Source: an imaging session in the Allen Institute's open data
# A burst in the blank: inhibitory neurons of visual cortex early in learning

A grating appears for a quarter of a second and goes away. In this mouse, the activity of inhibitory neurons in primary visual cortex then dipped together, and about a third of a second after the grating had gone, three quarters of them rebounded in a shared burst. Nothing was happening on the screen at that moment. Most cells near the cortical surface were more active during this burst than during the grating itself.

The burst was not a fixed property of the circuit. It was missing for the first minute and a half, grew in while the mouse kept walking at the same average pace, lasted for some fifty minutes, and all but vanished when the mouse broke into a fast run. Over the same hour, the cells' response to a change of grating during walking roughly doubled, although the mouse got no better at reporting changes.

## The cells and the task

Cortical inhibitory neurons come in several families. Broadly, parvalbumin (PV) cells inhibit the cell bodies of excitatory neurons, and somatostatin (SST) cells inhibit their dendrites. VIP cells mainly inhibit other inhibitory cells. Neurogliaform cells, common in layer 1, spread slow inhibition around them. Here a fast calcium indicator, jGCaMP8s, was targeted to inhibitory neurons of all families. Excitatory cells were invisible, and any assignment of a cell to a family below is a guess.

The mouse was a female about three and a half months old, head-fixed on a running disc. Eight planes, stacked from 25 to 290 µm deep under a patch of cortex 400 µm wide, were each imaged about 11 times a second. They span nominal layer 1 and layer 2/3. The account rests on 358 cell bodies, leaving out cells at the drifting edges of the image and second sightings of a cell in a neighbouring plane. Activity is given as ΔF/F, the change in fluorescence as a percentage of the cell's baseline.

The mouse was at an early stage of training in change detection. A grating flashed for 250 ms every 750 ms, with a blank screen between, 4,797 times in an hour. On 182 flashes it turned by 90 degrees, and a prompt lick earned water. For 50 minutes the mouse licked after 71% of changes, typically half a second later, but also after 25% of comparable repeats. In the last ten minutes she answered only 15% of changes. She walked at the start, stood still more and more, and then ran at about 30 cm/s for the final five minutes.

## 1. The inhibitory network dips and rebounds as one

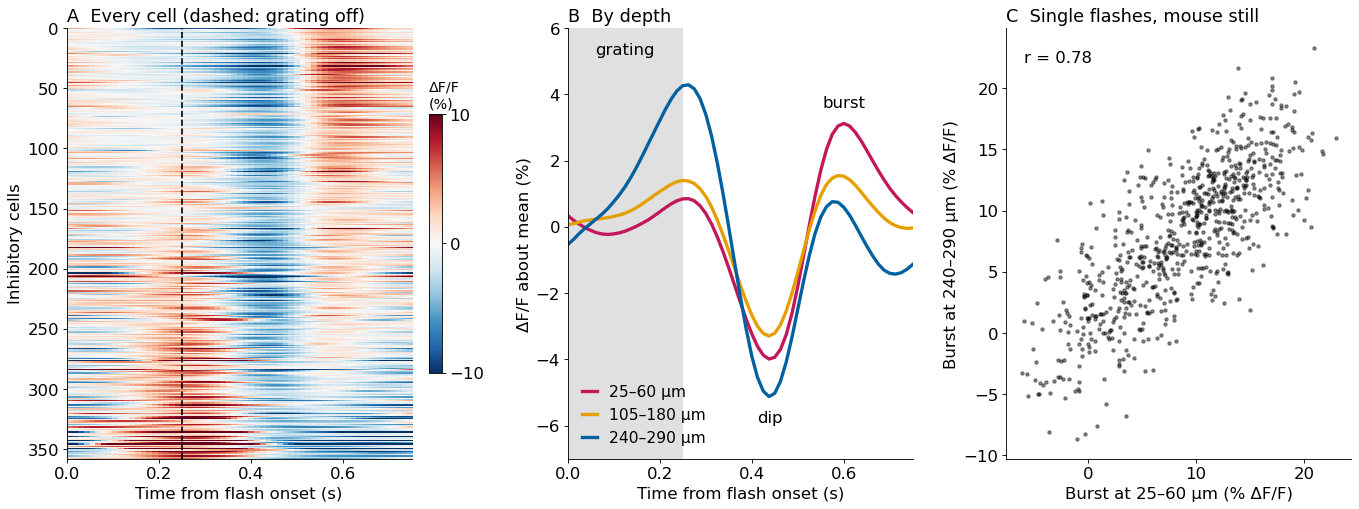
After a repeated grating, activity dropped in 322 of the 358 cells (90%), reaching a trough 0.44 s after flash onset. It then rose abruptly in 276 cells (77%), passing halfway at about 0.51 s and peaking at about 0.59 s. With flash times scrambled, at most one cell showed such a rise. The size of the burst, measured from the trough, averaged 5.1% ΔF/F over all cells. Most of that was recovery from the dip: the burst stood only about 1% above the level just before the flash. The grating raised activity 1.7% above that level, with 140 cells rising during it and 65 falling.

The burst varied greatly from flash to flash, and it varied throughout the imaged volume at once. With the mouse standing still, its size in the top 60 µm tracked its size at 240–290 µm with a correlation of 0.78. Sizes ranged continuously, with eight in ten lying between about zero and 14%. One burst said almost nothing about the next (correlation 0.09). Each flash seemed to set off a collective event whose strength was decided afresh.

Licks came at about the same delay, but they did not cause the burst. These figures come from flashes without licks, and the burst continued after the mouse had nearly given up licking. Her walking also followed the flashes, slowing on average from 12 to 8 cm/s just before the dip. The burst, however, was largest when she was still, which argues against both her gait and movement of the brain. The surrounding mesh of axons and dendrites showed it too, yet 259 cells kept it when that background was subtracted in full.

One candidate mechanism is a single cycle of a slow rhythm known from other work. Visual stimuli can set off 3–5 Hz oscillations in mouse visual cortex (Einstein et al., 2017), and such oscillations have been tied to the loop between thalamus and cortex (Nestvogel and McCormick, 2022). A shared withdrawal of excitation followed by a rebound would explain why so many different inhibitory cells move together, and why the two peaks of activity lie about 0.3 s apart. This remains an inference. The next flash arrived too soon for further cycles to show, and a delayed response to the grating's disappearance would look similar.

## 2. The burst takes a few minutes to appear

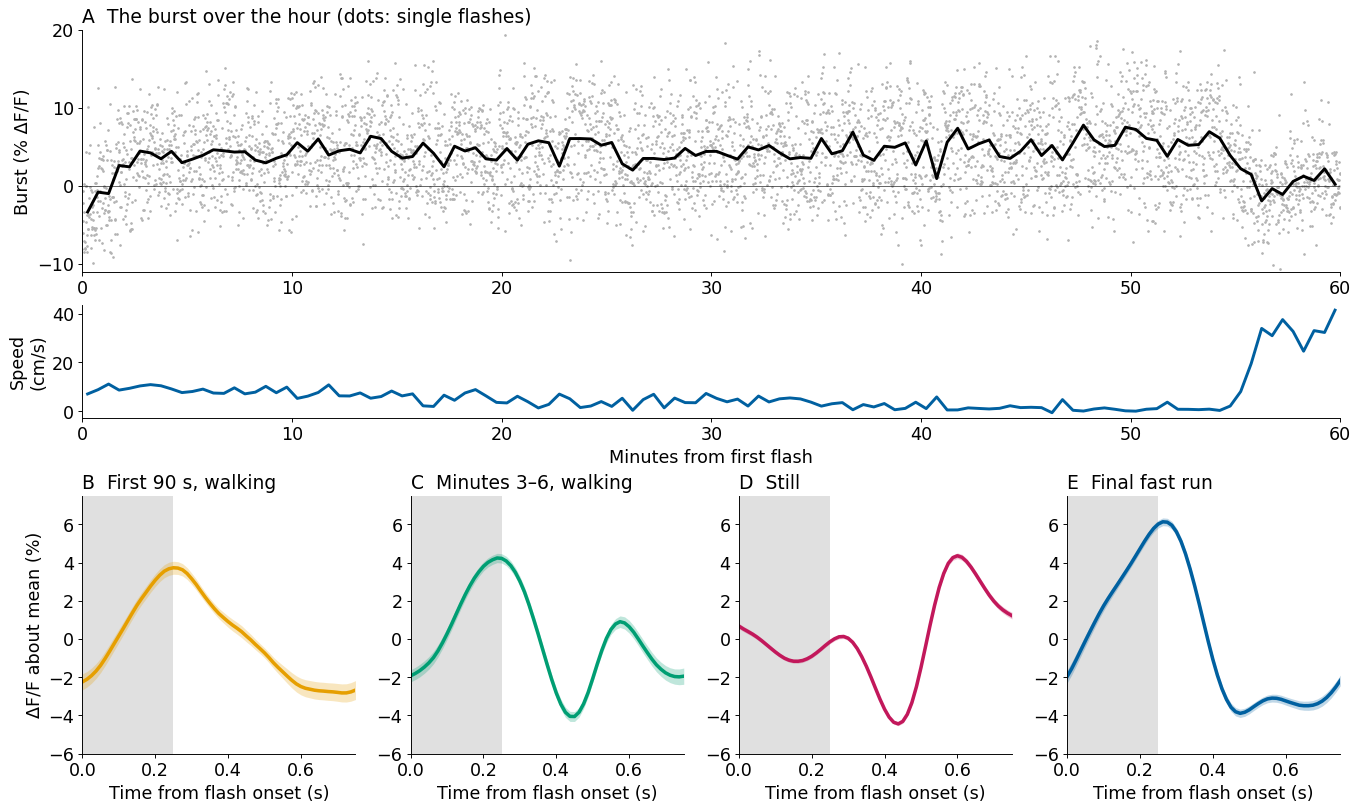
At the start of the session, the response to each grating simply decayed, with no sharp trough and no rebound. Among flashes when the mouse was walking and not licking, a clear burst (above 5%) followed 3% in the first 90 seconds, but 45% in minutes three to six. Her speed in the two samples was nearly the same, 11 and 12 cm/s. So was the response to the grating, 5.4% and 5.5%. The circuit changed what it did after the stimulus while leaving the size of its first response alone.

The burst approached its plateau with a time constant of about 85 seconds, or roughly 110 flashes. It grew at every depth and in 98% of the cells that later showed it. Speed, licking, recent rewards and overall activity did not account for its early absence: from their relation to the burst later on, a rise of 4.9% was expected in the first 90 seconds, whereas activity actually fell by 1.7%.

In other experiments, stimuli made familiar over days evoke oscillations near 5 Hz that novel ones largely do not (Gao et al., 2021). The build-up here could be a fast relative of that effect, with repetition tuning the circuit until it rings. It could equally reflect the mouse settling down after the start of the task, or the eye and thalamus adapting to the flashes. The cells were about 8% brighter in the first minute than in minutes three to six, and without a measure of pupil size, a fall in arousal at constant walking speed cannot be excluded.

## 3. Movement shifts the peak of activity from the blank to the grating

Locomotion raised activity in most cells. Of the 358, 282 (79%) followed speed upwards and only 23 (6%) went the other way. Mean activity was 9% ΔF/F during stillness, 20% during walking and 43% during the final run. This agrees with the finding that VIP, SST and PV cells all become more active with locomotion during visual stimulation (Pakan et al., 2016). Even the lull after a reward was mostly a matter of slowing down. Activity fell from 22% to 12% when a reward interrupted walking, but went from 9% to 10% when the mouse was already still.

On top of this general rise, movement changed when in the cycle the cells were most active. Across stillness, walking and fast running, the response to a repeated grating climbed from −1.8% to 4.8% to 7.2%. The burst went the opposite way, from 7.6% to 3.9% to nothing. The negative value in stillness partly reflects the previous burst fading. Clear bursts followed 69% of flashes in stillness and 7% in the run, although that run was a single episode. A plausible cause is that arousal depolarises thalamus and cortex, so that they relay the stimulus more strongly and are less prone to rebound. The fit to the known rhythm is imperfect, since Einstein and colleagues found it about equally often at high and low arousal.

The few cells that preferred stillness lay mostly near the surface. They made up 18 of the 149 cells at 105 µm or shallower, against 5 of the 209 below. All 18 declined during the grating, and their bursts in stillness were nearly twice those of other cells (13% against 7%). One subtype of putative neurogliaform cell is known to be most active in quiet, oscillating states (Bugeon et al., 2022), which makes it a candidate for this group.

## 4. The cells register a change whether or not the mouse reports it

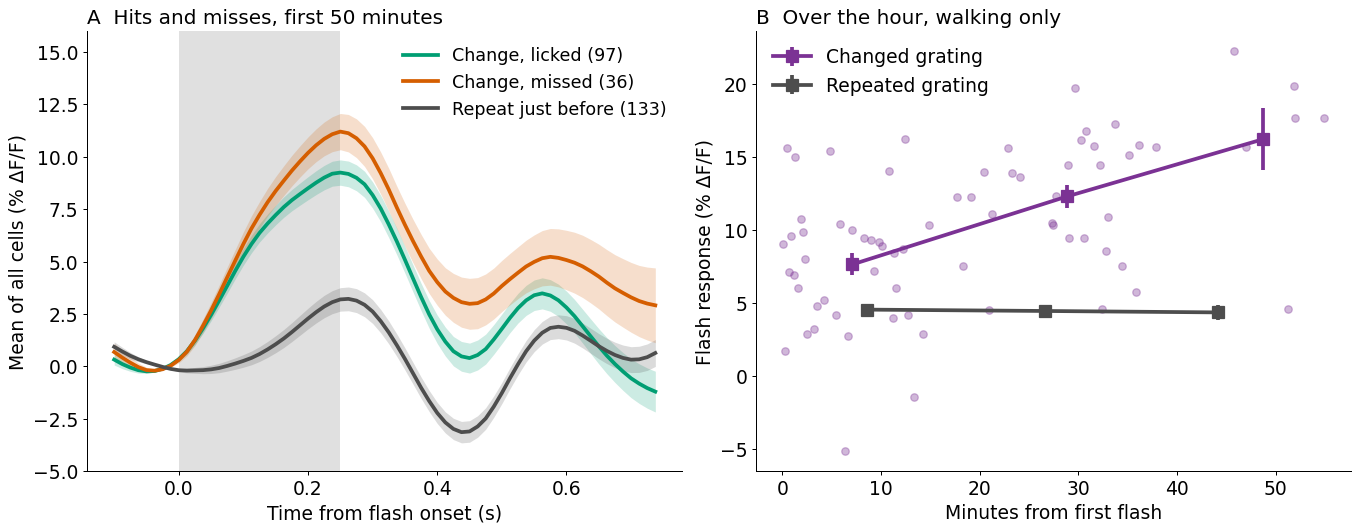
A new orientation broke through the weak response to repeats. Before the final run, changes evoked 9.1% ΔF/F, against 2.0% for the flash just before. The response was larger in 194 cells (54%) and smaller in only one. The extra activity reached half its size about 80 ms after onset, long before the typical lick, and was largely gone by the next flash.

The population's activity in the first 275 ms told a change from a repeat on 91% of held-out flashes, where chance is 50%. It recognised 91% of the changes the mouse licked for and 91% of those she missed. In the first 50 minutes, missed changes evoked slightly more activity than detected ones, though not significantly so. About half of those 36 misses drew a late lick, but over the whole session the population also recognised 92% of the 49 changes with no lick for over two seconds. Her misses therefore did not come from an absent change signal in these cells.

Her own running suggests that some missed changes were noticed. During the final run, on 15 changes that drew no lick, she slowed from 35 to 23 cm/s within about half a second. After repeats she barely slowed, from 33 to 31 cm/s. Earlier in the session there were too few such cases to establish the same effect.

The cells also signalled which grating was showing. Orientation could be read from the population's rise on 97% of changes, and from its level of activity on 99% of repeats. During repeats, nearly half the cells were reliably more active for one orientation. The change signal itself was broad: nearly all the cells that carried it did so on average for both orientations, the weaker response typically being two thirds of the stronger. The simplest mechanism is that inhibitory cells pool input from excitatory cells of many preferences, with some bias. Repetition would weaken the inputs for one orientation, and a change would recruit a rested set. This needs no explicit prediction, though the session cannot rule one out.

## 5. The change signal grows over the hour

An hour of flashes might be expected to wear responses down. Instead, with the mouse walking, the response to a change rose from 7.6% in the first 18 minutes to 12.3% in the next 18 and 16.2% in the 18 after that. The response to repeats stayed at 4.6%, 4.5% and 4.4%.

The last of those change values rests on only seven trials, because she seldom walked by then. Over all changes in those periods, the response rose only from about 8% to 10%, as her increasing stillness pulled responses down. Allowing for speed, braking, licking and the number of preceding repeats, the response across 159 changes gained 11 ± 2 percentage points per hour (estimate and standard error). The slope was positive in 87% of cells. It was as steep in the deep planes, whose focus moved by 3 µm or less, as in the superficial ones, which drifted by up to 13 µm. A general brightening of the signal would also have enlarged the response to repeats.

Behaviour did not follow. The mouse answered 75%, 73% and 67% of changes in successive thirds of her first 50 minutes, with false alarms steady near 25%. The growth might reflect strengthening of inputs that are repeatedly followed by reward. It might instead reflect a slow change of state, as thirst fades, that favours responses to rested inputs. One session cannot separate learning from satiety.

## 6. Some cells ramp between flashes and surge when the flashes stop

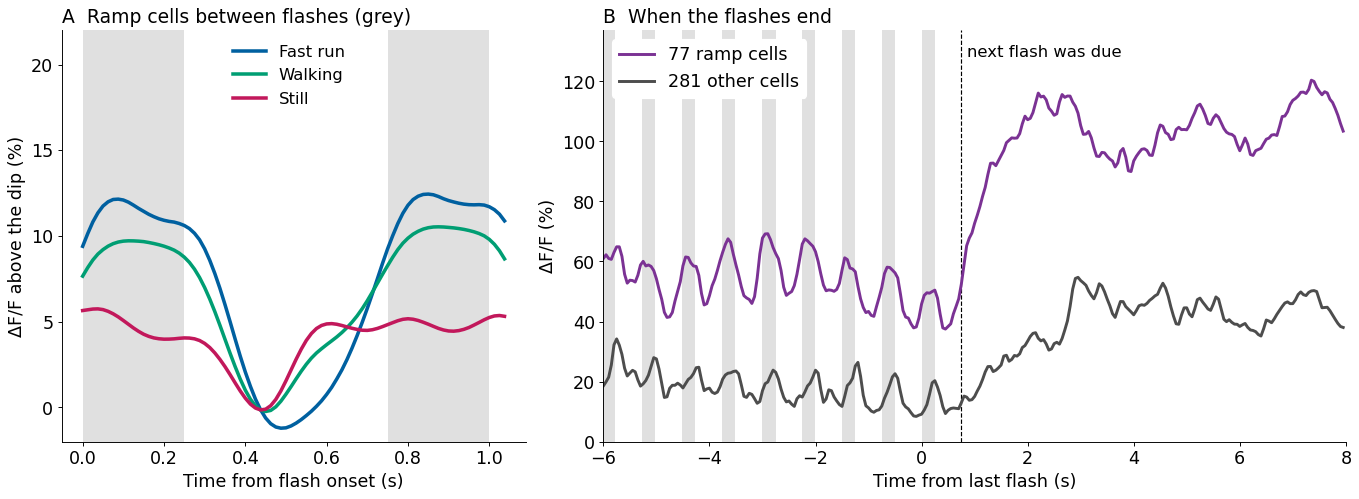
In 77 cells (22%), activity kept climbing through the late part of the blank, after the time of the burst. It levelled off once the next grating appeared and fell only after that grating had gone. These cells lay at all depths and followed locomotion more closely than the rest. Their ramp measured 5.2% during walking and 9.0% during the run, but only 0.5% in stillness. The mouse tended to speed up between flashes, yet the ramp was just as large when she was slowing.

The end of the session suggested where the ramp was heading. When the next flash failed to come, these cells went on climbing and gained 46 percentage points within two seconds of the last flash, against 12 in the other cells. The rise began while the mouse was running steadily, though she then licked and briefly stopped. This happened only once, but just one of 4,762 other moments in the session showed a rise as large. Across all cells, the size of the ramp during the task predicted the size of this final rise (rank correlation 0.50).

The ramp cells then stayed high for the remaining 20 seconds, averaging 98% ΔF/F against 57% beforehand. The other cells followed more slowly, from about 23% to 40%, so the rise was not confined to one group. The start of the session gave the mirror image. The ramp cells' activity halved, from 47% to 23%, when the flashes began, although the mouse also slowed at that point.

This resembles VIP cells, which ramp between familiar images and climb further when one is omitted (Garrett et al., 2020), and which are suppressed by high-contrast gratings (Millman et al., 2020). Such ramps can look like anticipation. Here the cells were already active before any flash had been shown, and they stayed active long after the last one was due. That favours a simpler guess: locomotion drives them steadily, each grating restrains them, perhaps through SST cells, and the ramp is their escape.

## 7. Depth matters more than sideways distance

Cells near the surface favoured the blank, and deeper cells favoured the grating. Activity was higher during the burst than during the grating in 69% of cells at 25–60 µm, 56% at 105–180 µm and 26% at 240–290 µm. The burst itself was of similar size throughout, at 4–6%. What changed with depth was the response to the grating, from about zero at the top to 4.0% at the bottom. The gradient was steep during walking (44% of superficial against 8% of deep cells) and shallow in stillness, when the blank dominated everywhere (90% against 79%).

Fluctuations not explained by stimulus, speed or licking were widely shared, with a mean correlation of 0.23 between pairs of cells. Sideways distance hardly mattered. Within a plane, cells less than 50 µm apart correlated at 0.28, and cells more than 300 µm apart at 0.26. Cells separated by 200 µm or more in depth correlated at only 0.18. The same contrast remained with the background fully subtracted.

Part of this structure persisted without a stimulus. In 33 seconds without flashes before and after the task, the pattern of pairwise correlations resembled that during the task (correlation 0.31, against zero for shuffled activity). Equally short stretches of the task matched better, at about 0.53.

The probable basis is layered input, together with the changing mix of cell families with depth. Deeper cells lie closer to the visual drive ascending from layer 4, while layer 1 receives long-range and modulatory input that spreads widely sideways. If the calcium signals reflect the inhibition these cells deliver, then in a walking mouse it continues throughout the cycle, peaking with the grating in deeper cells and after it in many superficial ones. Whether that late inhibition affects perception is open. In this mouse, the size of the burst just before a change did not predict whether she would report it.

